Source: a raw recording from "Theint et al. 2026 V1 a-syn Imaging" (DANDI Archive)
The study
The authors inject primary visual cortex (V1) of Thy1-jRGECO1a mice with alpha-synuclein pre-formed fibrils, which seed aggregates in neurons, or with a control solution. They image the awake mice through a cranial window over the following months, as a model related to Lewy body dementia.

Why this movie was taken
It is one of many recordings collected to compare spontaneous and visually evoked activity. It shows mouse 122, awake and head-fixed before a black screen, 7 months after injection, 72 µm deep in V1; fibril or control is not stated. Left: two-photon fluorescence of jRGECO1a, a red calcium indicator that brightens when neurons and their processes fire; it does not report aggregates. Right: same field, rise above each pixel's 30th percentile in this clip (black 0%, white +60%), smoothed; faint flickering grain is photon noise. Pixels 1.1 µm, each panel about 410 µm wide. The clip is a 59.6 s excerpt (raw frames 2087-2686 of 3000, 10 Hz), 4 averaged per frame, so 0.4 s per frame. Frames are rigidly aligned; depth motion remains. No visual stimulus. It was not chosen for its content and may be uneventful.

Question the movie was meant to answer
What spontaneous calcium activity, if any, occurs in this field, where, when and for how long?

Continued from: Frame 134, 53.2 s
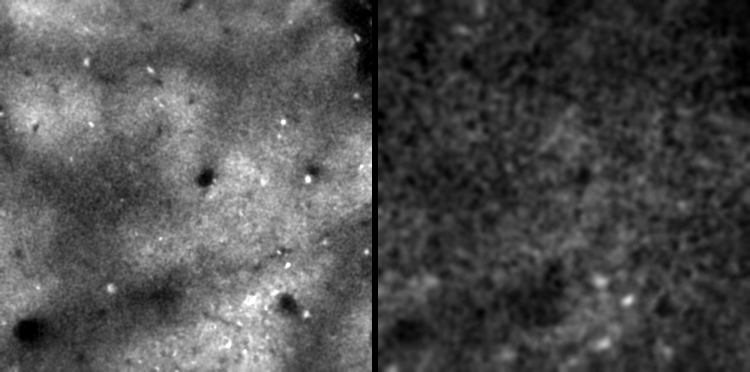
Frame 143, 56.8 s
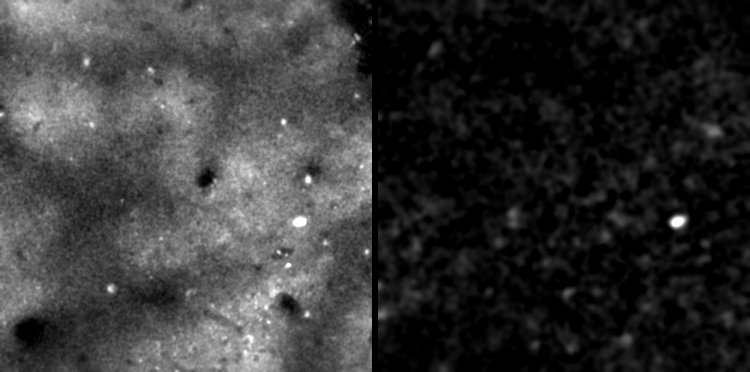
The first small cell probably fires again, a train of spikes that keeps its calcium high. At rest to 54.4 s, it is about 50% above its resting level at 54.8 s, saturates in the next frame and stays a solid oval through 56.8 s, while the haze around it falls below baseline. Relative to that haze it rises further, to about 70% by 56.8 s, which suggests continued spiking rather than passive clearance, though depth drift could add to this.

Beside the lower vessel, a process is brightest at 53.6 s, still strong at 54.0 s and weaker in place at 54.4 s, as expected for calcium clearance after firing. A different spot about 15 µm away lights at 55.2 s, then fades stepwise to a trace by 56.0 s. Two spots above the lower shadow also appear at 55.2 s and dim by 56.0 s; structures lit at both places before, most recently at 34.8 s.

All of these 55.2 s spots arise with a broad neuropil rise, and the tissue texture shifts then toward that seen at 2.8-3.6 s. Displacement therefore probably contributes, with or without arousal. The small cell had already lit at 54.8 s, before that shift was marked, and clearly outlasts the rise.

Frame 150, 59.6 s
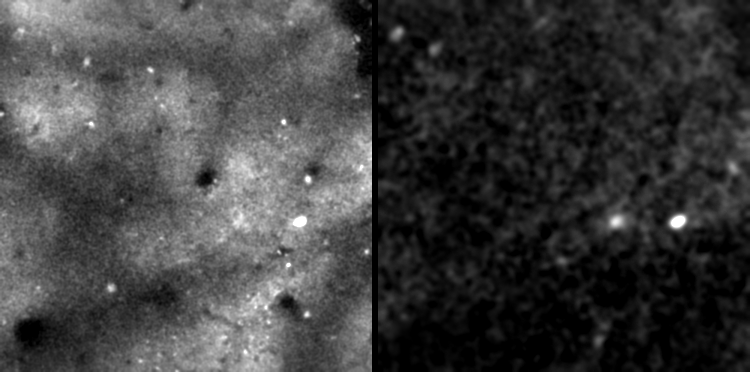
The first small cell probably keeps spiking until the clip ends. It is lit as the same solid oval in every frame since 54.8 s, at least 4.8 s, far longer than clearance after one brief burst, and second only to its bout of nearly 7 s near the start. Its signal against baseline weakens at 58.4 s, when nearly all the tissue is about 10% below its usual level. Against its immediate surroundings it is then still about 70% above rest, and it peaks at about 90% at 58.0 s, so the dip belongs mainly to the field rather than to its firing. A shifted plane could hold a bright cell in view, but nearby steady puncta keep their places, favouring sustained calcium.

The neuropil recovers from 58.8 s, but only above an oblique edge parallel to the vessel shadow, so changing shadow or tilt probably contributes. A weak process beyond the upper vessel, also lit during the cell's bouts at 2.8 and 40.8 s, is lit at 58.4 and 58.8 s against dim haze, plausibly a small local event or a shared drive. A spot at the field's margin by the large lower vessel peaks at 58.8 s and fades, though lateral movement could expose it. About 70 µm from the cell, a structure begins to rise by 59.2 s and flares at 59.6 s, too late to follow.

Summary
In superficial V1, spiking or local synaptic input lets calcium into dendrites, axons and occasional cell bodies, and jRGECO1a brightens until the calcium is cleared. Here most of the neuropil stayed near baseline while a few small structures lit, one or a few at a time.

One small cell dominated. The compact body that lit in the first seconds and the small cell active later occupy the same place and are the same soma. It was bright from 2.8 to 9.2 s, at 34.8-35.2 s, 40.8-42.4 s, 46.0-46.4 s, and from 54.8 s to the end, about a quarter of the clip. A neighbouring small soma about 22 µm away fired separately, mainly at 14.4-16.0 s and again around 17.2, 19.6-21.2 and 26.4-27.2 s. A third, weak profile between the two upper vessels, about 58 µm from both, mostly rose and fell with the haze.

Broad neuropil rises came at 2.8, 24.8-25.2, 32.4, 34.8, 48.4, 53.2 and 55.2 s. Those at 2.8 and 55.2 s came with a similar change in tissue texture, so displacement probably contributed. The others showed no clear texture change.

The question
The movie answers largely. Spontaneous activity occurs and is sparse. The clearest source is the small cell: about 6.8 s from 2.8 s, two to five frames (about 1-2 s) in each of three middle bouts, and at least 4.8 s before the end. It lit at 40.8 and 46.0 s with normal tissue texture, and stayed lit when the haze dimmed by about 10%, so neither displacement nor general brightness explains it well. Its neighbour gives three separate periods, of about 4, 2 and 1 s.

Scattered processes, mostly in the lower and middle neuropil, give likely events of about 0.4-2 s. The best are at 25.2-26.0 s, 33.6-34.4 s and 53.6-54.4 s; several sites lit more than once. Shared neuropil activity is plausible in the broad rises but not proven, because small depth shifts cannot be measured here. Treatment is unstated, so no effect of alpha-synuclein can be inferred.

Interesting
1. The small cell appears as a ring when its signal is modest and as a solid oval when bright. The indicator carries a nuclear export signal, and nuclear filling was not seen in these mouse lines (PMC6181368), so bright cytoplasm hiding a small nucleus, or a plane missing the nucleus, is likelier than calcium reaching the nucleus. Bouts of up to nearly 7 s could be ordinary spiking or stress. I am fairly sure it is active, but unsure of the cause and cell type. Fast volumetric imaging with a static nuclear marker, then staining of the same cell, would test this.

2. The haze swings by 10-17% within about a second, while steady puncta change less than half as much. Uniform changes in light therefore do not explain most of it. jRGECO1a in cell bodies of these mice loses half its signal in 0.1-0.2 s (PMC6181368), so abrupt falls need not be motion. Arousal is possible, but in darkness most V1 excitatory cells did not respond to locomotion (PMC5030095). I favour neuropil activity mixed with motion, with moderate confidence. Pupil and locomotion recording, plus a calcium-insensitive second channel, would separate these.

3. Several puncta remain bright in place from 0 to 59.6 s without matching calcium rises. They may be indicator trapped in lysosomes, as shown by LAMP-1 staining in V1 neurons (PMC4846379) and reported in Thy1-jRGECO1a mice (PMC6181368), or autofluorescent lipofuscin. Confidence is moderate. Emission spectra and LAMP-1 staining could distinguish them, and uninjected mice would show whether they depend on injection.

